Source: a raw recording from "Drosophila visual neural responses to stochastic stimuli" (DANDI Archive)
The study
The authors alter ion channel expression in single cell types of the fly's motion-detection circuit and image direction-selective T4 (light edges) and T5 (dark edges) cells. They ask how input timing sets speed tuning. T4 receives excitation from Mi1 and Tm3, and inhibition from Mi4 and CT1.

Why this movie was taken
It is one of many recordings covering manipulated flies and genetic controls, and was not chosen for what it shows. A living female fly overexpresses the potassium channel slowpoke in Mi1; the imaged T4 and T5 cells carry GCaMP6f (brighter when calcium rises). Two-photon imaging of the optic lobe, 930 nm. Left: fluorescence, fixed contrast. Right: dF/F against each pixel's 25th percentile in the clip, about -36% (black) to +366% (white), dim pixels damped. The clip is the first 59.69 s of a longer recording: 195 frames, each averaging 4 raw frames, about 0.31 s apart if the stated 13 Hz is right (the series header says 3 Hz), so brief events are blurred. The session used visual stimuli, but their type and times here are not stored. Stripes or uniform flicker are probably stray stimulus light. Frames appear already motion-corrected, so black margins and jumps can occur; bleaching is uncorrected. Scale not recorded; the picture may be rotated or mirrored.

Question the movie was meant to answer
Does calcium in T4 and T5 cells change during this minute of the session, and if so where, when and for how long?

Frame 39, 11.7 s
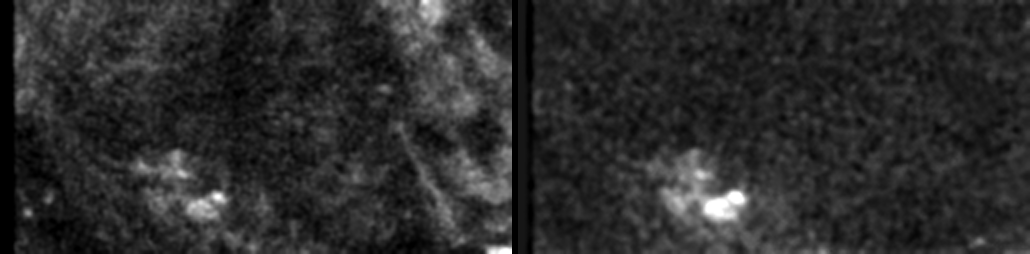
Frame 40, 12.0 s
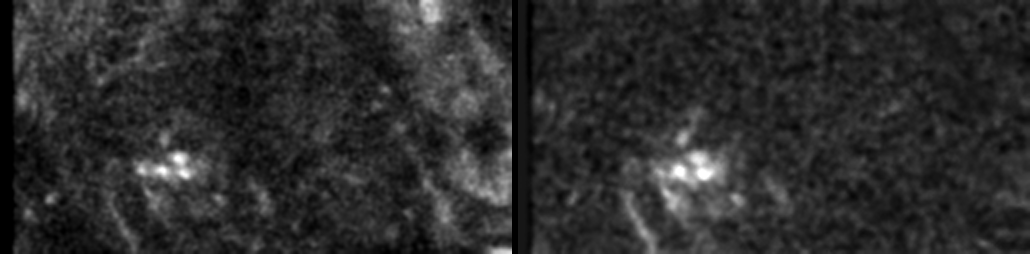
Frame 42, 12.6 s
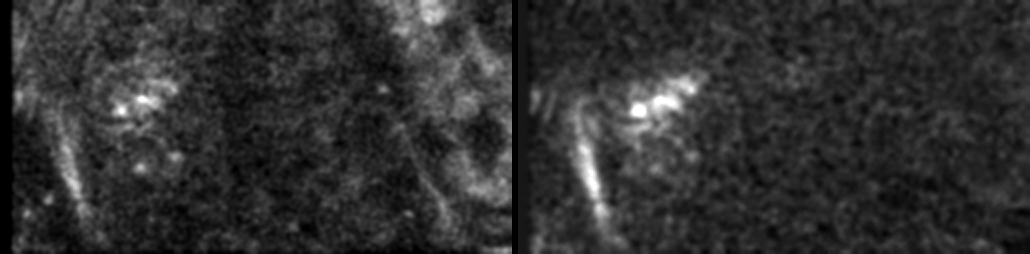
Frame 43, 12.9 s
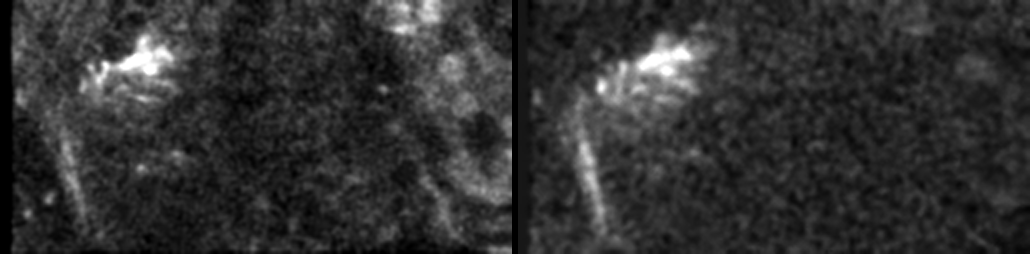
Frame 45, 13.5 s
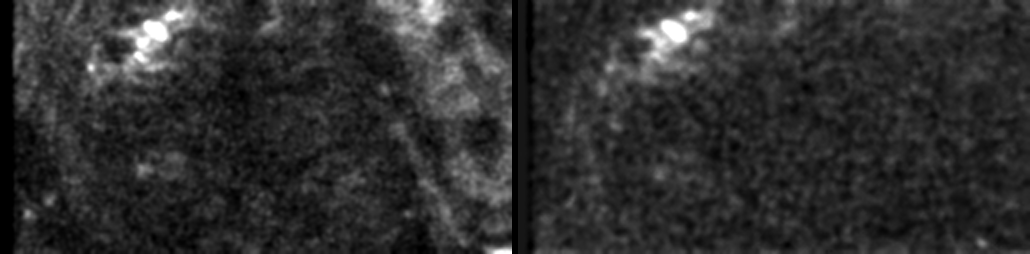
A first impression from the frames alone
Opposite directions may run along two adjacent parallel strips, not one shared path. Seen: at matching distances along the route, the clusters of the reverse crossings (33.8, 34.5, 45.8, 46.2 s) lie consistently nearer the flanking tissue than those of the forward crossings (11.7, 12.0, 12.6, 23.7, 59.7 s). At 33.5 s two separate arbors are lit side by side: one where the forward crossing ended and one in the displaced strip. My notes called the paths largely overlapping, which understates this offset. Established: each lobula plate layer receives T4/T5 cells preferring one direction, and layers of opposite preference are neighbours. Inference: the two strips could be a pair of opponent layers. That would support the lobula plate reading and give a functional layer border. The offset is too consistent to come from the small alignment shifts.

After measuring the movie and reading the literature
Opposite motion directions light adjacent parallel strips
In three of six recordings, activity sweeping one way lit one strip of a fly's motion-sensing nerve cells and activity sweeping back lit the strip beside it, which fits the known layered layout of these cells and is not a new phenomenon.

The decisive tests, a stimulus log, a layer marker and many cycles, cannot be run on this clip. What follows rests on one sweep per direction and polarity.

T4 and T5 cells report moving light and dark edges, and their endings in the lobula plate are sorted into layers by preferred direction. The first reader suspected that sweeps in opposite directions used neighbouring strips. The pixels agree below row 30.

Four waves cross the tissue: two climb, then two descend. With residual movement at most 0.5 pixel, the descending waves lie 23.1 +/- 4.9 pixels nearer the right-hand cell bodies in 18 of 18 blocks for the first pair, and 23.1 +/- 6.5 in 17 of 17 for the second. Waves in the same direction differ by about one pixel. Preference in the first pair predicts the second in 125 of 142 blocks, and few spatial shifts do as well. Averaging, smoothing and projection do not make the offset: sums and single brightest frames give 22 to 26 pixels.

Background light is low, high, low, high, low between waves, with matching timing in other flies. I infer light and dark edges in turn, then the same reversed. Position would then follow direction, not polarity, as where T4 and T5 endings share a lobula plate layer.

Three of six flies show this: the main one, one of the same genotype and, most clearly, a Mi4 control. So slowpoke in Mi1 is not required, though that rests on one control. Two flies do not: in one, strips divide by polarity and opposite sweeps share them, perhaps dendritic tissue; the other is noisy and leans the same way. One moved too much.

Other results also count against a clean split. An upper-left patch responds to both light sweeps (1.65 and 1.73). The brief third upward wave sits 3.8 pixels off the first in 7 of 7 blocks. Whole-pattern correlations are weak in the main movie and absent in the same-genotype fly, and an offset along the principal axis was inconsistent for dark sweeps. The strongest pixels overlap little even for same-direction pairs (0.11, 0.12).

The layout itself is established: PMC8769539 maps it with the same indicator and with light and dark edges, PMC5047565 with gratings, and PMC5582866 names the layers. The source paper could not be opened. The observation is real; the layer reading is well supported but unproven here, and nothing about the strips is new.

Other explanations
1) Motion or registration: excluded here, at most 0.5 px against 23 px. 
2) Averaging or projection: 4-frame averaging smears along the sweep, and smoothing is a few px. The offset survives summing instead of maximum (24.4 and 21.9 px, 18/18 blocks each) and using the single brightest frame (25.5 px, 18/18; 22.9 px, 17/17), with same-direction differences at most 2.2 px. It did not produce the effect. Probability <0.02. 
3) Excerpting: one cycle per polarity, so a chance response pattern on that pass is not excluded within this fly; two replicate flies make it unlikely. Probability 0.03. 
4) Dendritic neuropils rather than layers: predicts division by polarity, seen in rec_15982346, not here. Probability 0.04. 
5) Sweeps oblique or not at the same visual positions, so retinotopy displaces them: untested without the log. Probability 0.06. 
6) Mi1-slowpoke effect: the Mi4 control (1 fly) shows the same, so slowpoke is not required; an effect on its size is untested.

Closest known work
Nearest: PMC8769539 (passages read): GCaMP6f in T4/T5 terminals, ON and OFF edges, layers A-D, adjacent layers oppositely tuned. Same indicator, cells and inferred stimulus; it has logged directions and 14 flies. Nothing is left as new in the strip layout. 
PMC5047565 (passages read): two-photon imaging of terminals; gratings in four directions activate specific sublayers (caption of Fig. 1C). Differs: GCaMP5 and gratings. 
PMC5582866 (passages read): states layers 1-4 as front-to-back, back-to-front, up and down, for T4 and T5, citing Maisak et al. 2013. 
Maisak et al. 2013 itself: PMC3830704 not in the collection, not read.

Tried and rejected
Principal-axis offset for the curved strips of the main movie and rec_15982816: the axis is bent by fibres and curvature, giving inconsistent dark offsets; replaced by row-wise centroids, a choice made after seeing the maps. First direction-index agreement (r 0.80, 78% sign agreement) included fibres and neighbouring smoothed pixels; replaced by a block test without fibres and a shift null. Whole-pattern correlation is weak in the main movie and rec_15982816 and is reported as against. First registration run failed on an argument error.

